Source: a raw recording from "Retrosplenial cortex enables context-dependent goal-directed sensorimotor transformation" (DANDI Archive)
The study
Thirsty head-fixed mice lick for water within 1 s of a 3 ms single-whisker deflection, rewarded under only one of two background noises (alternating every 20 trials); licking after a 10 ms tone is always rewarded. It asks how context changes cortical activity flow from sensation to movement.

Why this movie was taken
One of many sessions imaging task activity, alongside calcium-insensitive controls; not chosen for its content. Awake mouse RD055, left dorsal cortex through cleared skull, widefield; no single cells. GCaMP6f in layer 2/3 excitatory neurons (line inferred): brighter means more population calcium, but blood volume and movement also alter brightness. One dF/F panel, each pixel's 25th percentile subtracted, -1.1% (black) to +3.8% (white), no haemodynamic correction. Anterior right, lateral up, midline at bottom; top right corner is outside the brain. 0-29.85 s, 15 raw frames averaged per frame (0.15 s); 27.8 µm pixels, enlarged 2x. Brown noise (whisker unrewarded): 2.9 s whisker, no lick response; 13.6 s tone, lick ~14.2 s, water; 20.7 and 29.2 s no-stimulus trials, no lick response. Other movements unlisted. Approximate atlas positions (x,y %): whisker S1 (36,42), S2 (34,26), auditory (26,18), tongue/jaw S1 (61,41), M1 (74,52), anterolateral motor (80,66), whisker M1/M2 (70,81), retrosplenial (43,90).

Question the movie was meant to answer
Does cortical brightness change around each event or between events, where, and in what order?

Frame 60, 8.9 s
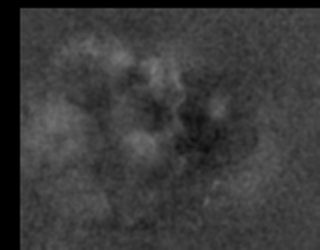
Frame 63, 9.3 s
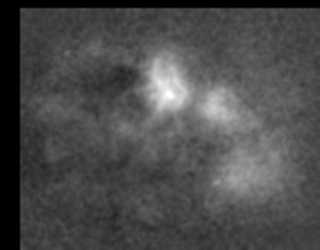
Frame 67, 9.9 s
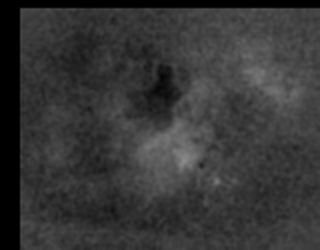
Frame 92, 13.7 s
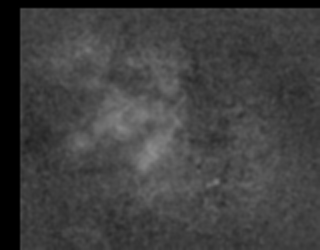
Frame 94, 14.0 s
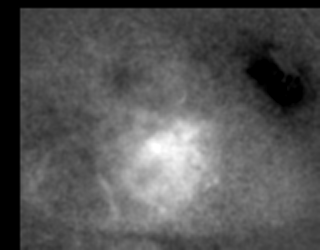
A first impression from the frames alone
Two kinds of trough: one leaves vessels brighter than tissue, the other darkens the vessels. Seen: in the troughs at 8.4 s and 9.9-10.2 s the branching lines stay as bright as or brighter than the dark tissue. After the lick (16.1-19.1 s) and at 21.6 s the vessels themselves are the darkest structures. Inference: the early troughs may reflect reduced firing or blood in the capillary bed, and the later ones surface artery dilation. Vessel-to-tissue contrast could therefore help sort troughs by cause within a single-wavelength recording. The per-pixel baseline could also set the sign of vessel contrast, so this remains a proposal.

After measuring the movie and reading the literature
Bright vessels in dips follow the chosen zero
In this brain-imaging movie the vessels looked bright during early dips mostly because of how each pixel's zero was set, while the slow vessel darkening later looks like arteries widening, was also seen in one mouse with no calcium sensor, and did not reveal what caused a dip.

Two tests this finding needs cannot be run here: a second wavelength, and raw images for vessel diameter and motion. What follows is about brightness only.

The first reader saw early dips in which branching vessels stay brighter than dark cortex, and later ones in which vessels are darkest, and proposed that vessel contrast sorts dips by cause.

The appearance is real as displayed: vessels exceed flanking tissue by 0.14-0.23% at 8.4 s and fall 0.5-1.1% below it after the lick. Because masks were drawn in late frames, I repeated this with a mask from early frames and another from separate late frames; the darkening remained. At 9.9 s the loop is brighter only than the patch it encloses; several late windows do not beat shifted-mask nulls as displayed, and one set of lines does the reverse.

The early type is mostly a standing offset. It was present before the 8.4 s dip, and vessel and ring then fell together (-1.19, -1.14%). Re-zeroing to the pre-lick median removes it; the post-lick darkness stays. Against this, vessels do dip somewhat less than the darkest patches, as blur would give, though that is untested. In 5 of 5 clips with a usable mask the balance of bright- and dark-vessel dips moved with the baseline, in this clip from 1 of 14 bright to 10 of 14; RD044 moved least. So excerpting 30 s and subtracting its 25th percentile produced the sign. Smoothing could help vessels share tissue changes; averaging 15 frames cannot make a change lasting seconds.

The late darkening is slow, lasting through bright peaks as well as dips. Arterial dilation is the likely cause but is inferred. It followed earlier brightness in this clip (0 of 141 shifts as strong), but in RD055b and RD039 contrast and brightness rose and fell together, with weak later negatives. Contrast fell after 10 of 10 licks, yet only 5 of 10 falls were unusual for their clip, and RD044 and RD039 also darken without a lick, so I do not call it lick-locked. Registration found little late shift, but with high error.

In one GFP mouse artery-like lines darken, and under the displayed zero it shows 11 bright-vessel and 4 dark-vessel dips. The other GFP mouse could not be masked. Both types therefore occur without a calcium sensor in the one mouse testable; how often is unknown.

Whether any dip is firing or blood cannot be told. Vessel darkening with dilation and vessel artefacts in GCaMP are already described (PMC5003860, PMC12119086). What remains is a caution: compare changes in vessel contrast, not its sign, in percentile-zeroed movies.

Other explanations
(a) Vessel contrast identifies the cause of a dip (first reader): about 5%. Against: sign depends on baseline in 5 of 5 clips, both types in 1 of 1 testable GFP mouse. For: vessels dip less than the darkest patches at 8.4 and 9.9 s. Decisive test, two-wavelength reflectance, cannot be run here.
(b) Movement makes the late lines: about 10%. Estimated shifts in and after the late period are at most 0.15 native pixel (about 4 micrometres), positive control correct at 1.0, but registering dF/F rather than raw images gives high error (0.50-0.96), and early windows gave unreliable shifts up to 0.6. Not excluded as a contributor.
(c) The early dips are reduced firing: cannot tell. GFP clips show equally large dips (down to -4.0% in PB191, -2.5% in PB192).
(d) The 9.9 s patch is an undershoot after the 9.3 s burst in the same place: about 70%, neural or vascular unknown.
(e) Display clipping creates the effect: rejected; it reduces both contrasts.

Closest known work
Nearest, opened by keyword: PMC5003860 (Ma et al. 2016). Same: darker vessels in a 530 nm ratio image mean dilation; capillaries give blurred background; uncorrected GCaMP shows strong vessel artefacts. Differs: does not classify dips, uses reflectance.
PMC12119086 (opened by keyword). Same: vessel area or in-vessel fluorescence tracks apparent GFP changes; vessel and neuropil regions are compared to separate blood from sensor signal. Differs: mainly two-photon.
PMC7556878 and PMC7481125 (abstracts only): arterial dilation with locomotion and with sensory stimulation.
What is left as new: only the practical caution that a percentile zero sets the sign of vessel contrast; I did not search specifically for that.

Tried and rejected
First-component masks worked for RD044 and RD039 but caught patches or veins in RD055b, PB191 and PB192, so RD055b and PB192 masks were redrawn from their dark epochs, which makes their size of darkening partly circular. Counting dips whose contrast stayed within 0.2 (11/13, 9/15, 7/12, 9/13 in GCaMP, 13/15 in PB192; a check, the RD055b count from the poor mask) did not separate GFP from GCaMP; amplitude and mask quality were not matched. Trough counts differ between checks because the prominence threshold was 0.5 in one and 0.35 in the other.

